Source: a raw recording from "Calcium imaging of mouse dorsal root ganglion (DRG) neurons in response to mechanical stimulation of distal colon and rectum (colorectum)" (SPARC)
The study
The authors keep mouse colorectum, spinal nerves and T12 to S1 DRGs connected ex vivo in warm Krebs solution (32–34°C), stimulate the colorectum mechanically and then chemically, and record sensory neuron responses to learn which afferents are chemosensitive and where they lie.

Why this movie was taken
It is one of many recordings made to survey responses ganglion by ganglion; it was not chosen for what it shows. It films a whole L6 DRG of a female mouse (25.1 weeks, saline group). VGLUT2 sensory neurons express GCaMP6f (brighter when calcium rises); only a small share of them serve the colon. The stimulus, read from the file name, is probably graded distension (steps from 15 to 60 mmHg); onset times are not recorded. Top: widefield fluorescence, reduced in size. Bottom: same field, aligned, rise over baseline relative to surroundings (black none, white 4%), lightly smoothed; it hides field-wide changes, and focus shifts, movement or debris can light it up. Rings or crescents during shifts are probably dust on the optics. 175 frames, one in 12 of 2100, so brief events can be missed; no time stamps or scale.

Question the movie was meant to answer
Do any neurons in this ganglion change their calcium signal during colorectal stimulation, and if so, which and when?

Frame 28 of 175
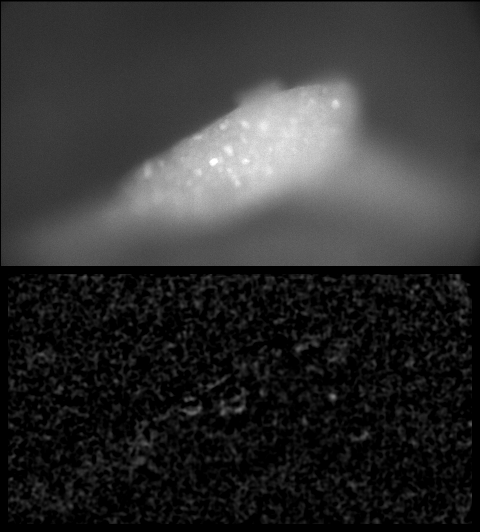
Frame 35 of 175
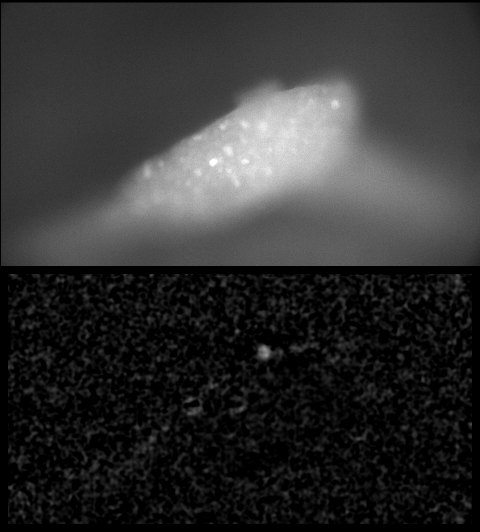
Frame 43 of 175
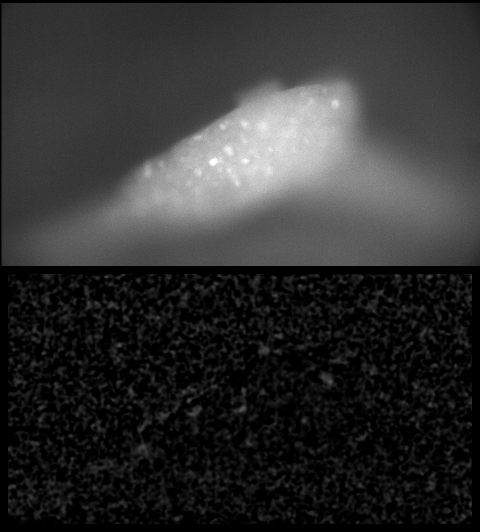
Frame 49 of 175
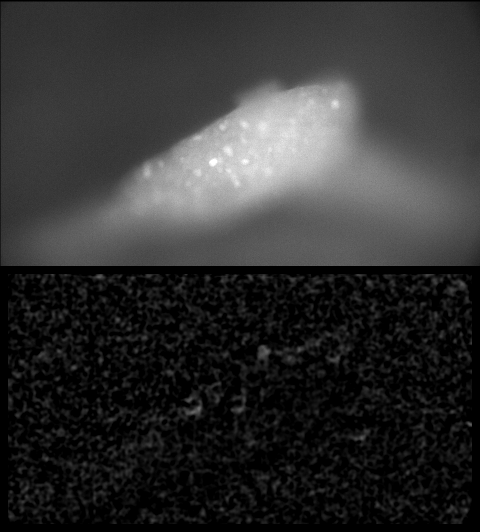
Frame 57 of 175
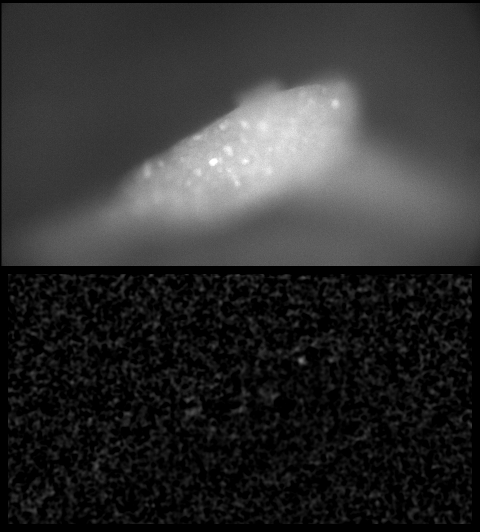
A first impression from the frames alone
The clear responder may fire in a slow rhythm that runs through both pulls and releases. Seen: combining the notes, its GCaMP6f peaks fall near 28, 38, 62 (faint), 73, 86, 101, 113, 128 (small), 140 and 155. Gaps are about 10 to 15 sampled frames, except 38 to 62, which is about two such gaps. Peaks come at different delays after the pulls (24, 57, 89, 122), and two (86, 155) fall in returned tissue. Inference: if a sampled frame is about 0.2 s, the period is roughly 2 to 3 s, and stretch may set burst size while something else sets timing. Candidates are rhythmic gut contraction acting on the ending, intrinsic bursting of the afferent, or a pulsing perfusion or pressure source. The summary describes growth and after-discharge but not this regularity. Weak points: few cycles, two very weak peaks and one saturated plateau.

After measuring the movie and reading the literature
Gut-nerve cell flashes repeatedly, rhythm not proven
One sensory nerve cell brightened seven to ten times while the gut was stretched and released; the flashes are real and not tied to the stretch steps, but their even spacing of about 2.7 seconds rests on six clear flashes late in one recording and was seen in none of 15 other active spots.

What could not be tested comes first: the 2100 full-rate frames, a repeat run of the same cell, and any pressure, motility or spike record. The claim below covers one cell in one movie.

A small neuron in the blunt end of this L6 ganglion is the clearest responder. In the fluorescence panel its soma brightens by up to 7% while surrounding tissue stays flat, unsaturated. Six peaks (28, 74, 87, 100, 113, 140) survive all 16 choices of region and smoothing; 155 survives 14, 38 survives 12, 62 nine and 128 only five. So the flashes are real, but two of the ten listed are near noise.

Border shifts give four pulls of 25 sampled frames at 24, 57, 89 and 122. The paper's steps last 5 s, so a sampled frame is about 0.2 s. Peaks fall 4 to 33 frames after the last onset with no phase locking (R 0.09). The steps do not set the timing.

Evidence for a clock is mixed, and much of it went against. The ten peaks give p 0.33 or 0.04 depending on the minimum interval allowed, the eight strong ones 0.74 or 0.30, and the spectrum is ordinary. Six strong peaks from 74 to 155 fit a 13.4-frame grid, about 2.7 s; after correction for picking the best run, p is 0.018 or 0.076, or 0.0025 to 0.045 with the doubtful peaks included. The first-step peaks lie off that grid. None of 15 other active spots, in this movie and three more of the ganglion, shares the period.

Background, focus and motion do not explain the peaks, although the whole-ganglion correlation is 0.31 and within-hold vertical motion correlates up to 0.56 at differing lags. Gut contraction remains possible: the published Krebs recipe lists no nifedipine, and ganglion motion is a poor measure of the gut.

The ordinary account is enough. A transient here lasts 1.31 s at 0.5 Hz stimulation, so separate short volleys would give such peaks. Stretched mouse colon afferent endings fire transients every 2.8 s on average with muscle and ganglionic transmission blocked (PMC3791392). I read the trace as low-rate discharge of a stretch-driven afferent; that is inference. What remains new is small: one soma whose discharge ignores the step clock and may be evenly spaced late in the record. The source text I read does not report this; its Figure 6B might show similar traces.

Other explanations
1. True slow intrinsic rhythm, about 18%. For: late run corrected p 0.0025-0.076. Against: six strong events; whole-series p 0.04-0.74 depending on peak set and null; peaks 28 and 38 are about 3.4 and 2.7 periods before 74, off the grid; 0 of 15 other spots share the period.
2. Rhythmic gut contraction driving the ending, about 13%. For: the published Krebs recipe lists no nifedipine. Against: no positive in-phase neighbour among 15 ROIs in the main movie; the largest |r| is -0.36 at lag -7, against random-ROI 95th percentile 0.36 and 99th 0.46. Within-hold motion is 0.02-0.21 px; its best correlation per hold reaches 0.56 vertically, at differing lags (5, 2, 2, 3, -3), so motion coupling is neither shown nor excluded.
3. Responses locked to pulls and releases, about 6%. For: small bumps at +4, +5, +6 after three onsets; a rise at 83 just after release at 82. Against: large peaks at +17, +11, +18; the 113 peak rises from 110, before release at 114; R 0.09.
4. Pump, lamp, focus, motion or processing artefact, about 3%. Zero-lag r: background 0.18, focus 0.22, whole ganglion 0.31 (not nil), residual shift -0.04 and -0.07; annulus flat.

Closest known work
PMC3791392 (opened), nearest: calcium transients in mouse colon spinal afferent endings under maintained stretch; mean interval 2.8 s, minimum 1.4 s, N=14, in nifedipine and hexamethonium; abolished by TTX. Same: stretch-activated repeated discrete discharge at nearly this interval. Differs: endings, steady stretch, roughly 0.1-s transients; regularity not reported in the passages read. Left as new: only that one soma's peaks ignore step timing and may be evenly spaced late in the record.
PMC7991386 (opened): same preparation; 1.31-s transients; classifies by threshold, not timing.
PMC6513768 (opened by keyword): 791 afferents, same steps; no rhythm text found.
PMC8355373 (opened): mouse colon motor output near 2 Hz, much faster than 0.37 Hz and motor.
PMC3081829 (abstract only): oscillations in injured DRG neurons.

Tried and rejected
Processing as cause: the bottom panel is smoothed in time and clips, so I used the top panel, which shows the same peaks; the 12-fold decimation cannot be undone, but events spanning several samples are unlikely to be aliased (inference). My own smoothing adds false bumps in random ROIs, and peak count changes with ROI and smoothing, 6 to 11. Background, focus and residual motion as source: correlations small but not zero; the motion measure mixes border offsets quantised at 0.5 px and is weak. Spot x236 y118 also fluctuates, CV 0.51, grid p 0.84, beside a dust ring: not used. Locating the target in other layers failed. Spectral peak at 0.073 per frame is not above simulated irregular bursts. A check failed, rerun as 19; folders other7 and other9 were already on disk, listed only.

